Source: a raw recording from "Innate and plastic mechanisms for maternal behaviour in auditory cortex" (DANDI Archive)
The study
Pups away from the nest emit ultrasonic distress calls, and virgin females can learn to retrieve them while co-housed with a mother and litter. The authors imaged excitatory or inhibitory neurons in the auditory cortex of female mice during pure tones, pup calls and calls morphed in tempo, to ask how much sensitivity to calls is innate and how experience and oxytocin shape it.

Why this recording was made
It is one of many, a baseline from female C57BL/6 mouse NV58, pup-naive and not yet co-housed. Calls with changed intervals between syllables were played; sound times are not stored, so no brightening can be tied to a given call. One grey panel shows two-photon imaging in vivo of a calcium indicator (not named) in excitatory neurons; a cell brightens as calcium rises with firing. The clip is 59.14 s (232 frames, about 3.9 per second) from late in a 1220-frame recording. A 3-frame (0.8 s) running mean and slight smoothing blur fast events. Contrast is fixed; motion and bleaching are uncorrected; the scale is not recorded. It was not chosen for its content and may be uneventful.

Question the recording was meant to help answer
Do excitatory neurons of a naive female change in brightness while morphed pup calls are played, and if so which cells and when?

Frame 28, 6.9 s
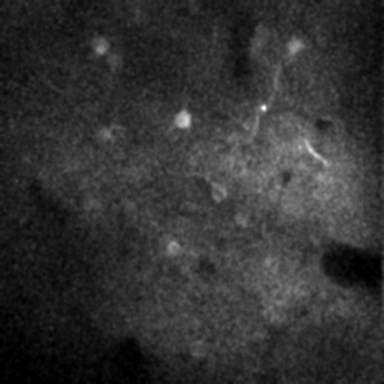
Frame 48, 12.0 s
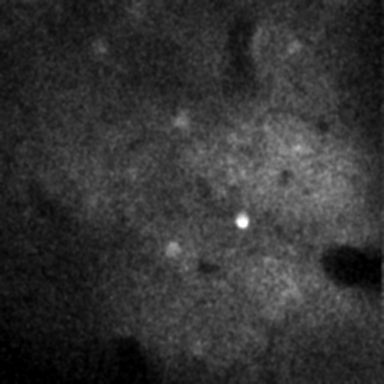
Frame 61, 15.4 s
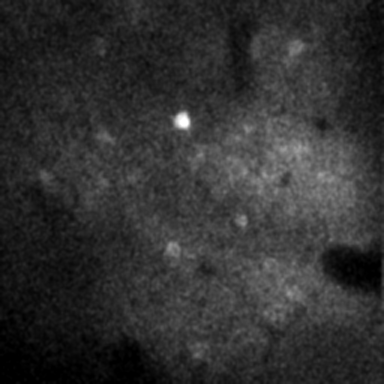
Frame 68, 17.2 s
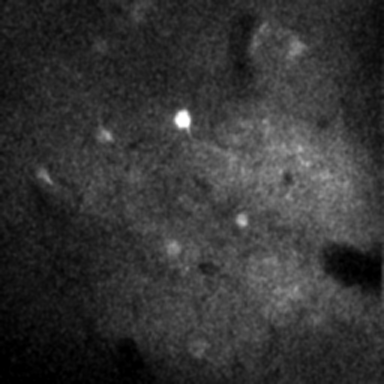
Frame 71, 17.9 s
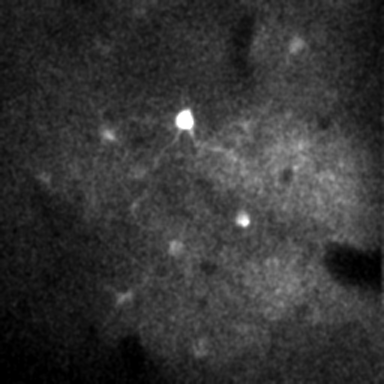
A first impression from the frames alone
The same scattered constellation lights up twice, about 24 s apart. Seen: around 6-7 s the far soma is bright, the thin process shows its intense spot, the curved segment is lit, and the ring soma then appears. Around 30-31 s the far soma is bright again, and the spot and curved segment reappear in the same places to within the precision of the contact sheets. The notes record the ring sharpening at 31.2 s. The notes matched the two processes but never linked the far soma and ring into one recurring set. Strong events in the central, flanking and band neurons at other times do not light this set, so the processes probably belong to other cells. Inference: either a recurring ensemble sharing input, or a recurring excursion to one particular depth. Both would be reproducible, and they need different evidence.

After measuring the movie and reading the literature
Twice-lit 'constellation' is probably one cell's branches
In one movie of a mouse's hearing cortex, a few separate bright threads lit up together twice, most likely because they are branches of a single nerve cell, while the two cell bodies that the first reader added to the set probably do not belong to it.

Limits first. Whether the pieces belong to one cell could be settled only by tracing them through depth, and whether they recur as a set only with all 1220 raw frames. Neither is available. There are two events.

A neuron fills a volume, but this microscope images one plane. Its branches can appear as unconnected threads and dots that flash together when the cell fires strongly. That is the most probable reading here, at about 0.75.

What is seen: a spot, the process through it, a curved process and a bar brighten at about frames 24-30 and again at 119-124, and not comparably between. A template from either event recognises the other at 0.67 and 0.65, while all remaining frames reach at most 0.10 and 0.21. Spot, curved process and bar reach half height within about a frame of each other; the lower process is about one to two frames early. Three-frame averaging cannot have created the events but limits timing to about 0.8 s.

The two cell bodies are not established members. The far one rises early and fires at frames 16 and 212 alone. The ring one is weak in event 2 and stronger later alone. Joint-rise tests give p=0.11 and 0.066, uncorrected for twelve somata. So the reader's wide recurring ensemble is unsupported, though the far soma does brighten both times.

Depth change is unlikely but not excluded. Against it, both events lie within the normal range of a depth index calibrated on two other recordings, and matched frames are dark. For it, static texture is slightly more alike in the two events than expected (p=0.035), and injected controls show that small shifts would be hard to see.

The curved process and bar point towards the spot, as if it were a trunk or branch point. The alignment was noticed afterwards, the bar misses by 6 and 17 px in single events, and the upper process by 6-9 px. A horizontal process from another source also joins event 2. A second cell is therefore possible.

The arbor was not found in 0 of 2 other recordings of this mouse that were searched. A similar set, four foci lit twice, appears in 1 of 3 other movies opened.

Co-active sibling branches are known, including in auditory cortex (PMC9233502; PMC6974354), as is the danger of counting fragments as separate units (PMC12121936). The source paper could not be opened, and its record is silent. Nothing general is new. Any response to calls is untested.

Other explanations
1. Several neurons sharing input, including simply two neurons owning the spot and curved processes: about 0.18. For: far soma rises in both events; H joins event 2; co-activity alone cannot tell one cell from two well-coupled cells. Against: processes match each other more closely than either soma; both somata fire without them. 
2. Recurring change of depth: about 0.06. For: residual texture of static areas is slightly more alike in the two events than in other window pairs 94 frames apart (0.022 vs mean -0.057, p=0.035); texture components are raised in each event, though different ones (PC1 2.03 sd in event 1; PC2 1.98 and PC4 2.11 in event 2); there is lateral motion of up to 0.9 px near event 2. Against: on two axes calibrated with recordings 135 and 130, both events lie in the 5-95% range; 12 and 22 non-event frames with matched index have mean spot 0.3 and -3.8, max 9.6, versus event means 57.7 and 48.6; 30 of 208 windows resemble event 1's texture more than event 2 does. Four frames with event 2's lateral shift have spot at most 13.0. The injected control shows that a small displacement (0.1-0.2 of the between-recording change) gives only 0.03-0.06, so small depth shifts are not excluded. 
3. Noise, averaging or display: below 0.01 for the events. Spot is 13 and 9 robust sd and lasts 5 frames. Three-frame averaging can blur lags under about one frame and inflate within-event r, so synchrony is proved no finer than about 0.8 s. 
4. Sound-evoked activity: not testable without sound times; compatible with the best explanation.

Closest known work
Nearest: PMC9233502 (passages opened). Mouse auditory cortex, L2/3: tuft dendrites traced to one neuron typically have similar activity (about 0.69-0.74), with occasional local events. Same: area, two-photon calcium, sibling branches active together. Differs: anaesthetised, fear conditioning, cells traced. 
PMC6974354 (passages opened): V1 L5, sibling branches r=0.92, branch-specific events under 3%; sparse labelling. 
PMC6821494 (passages opened): motor cortex, most dendritic transients coincide with global events. 
PMC12121936 (passages opened): one structure can give disconnected ROIs far apart; ungrouped they over-represent one cell; z-motion can mimic signal. 
PMC8979587 (abstract only): some L2/3 branches fail to take up calcium. 
Left as new: nothing general; only this untraced example.

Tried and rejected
Template built from both events was circular for timing; replaced by held-out templates. Plain circular-shift correlation gives the far soma p=0.005, but it is a slow trace and two events only; joint-rise test p=0.11. The far soma's neighbour (115,60) joins event 1 only. The apex soma (296,45) lies above the upper process and shows faint excess over the median in both events but no new rise; not accepted as parent, nor excluded. A weak curved streak in recording 130 near frames 103-107 had no spot and was not counted. A check returned no output; its tests were rerun in a check. Recording 135's set had depth z -0.91 and 0.35 at its two events, not consistently displaced.

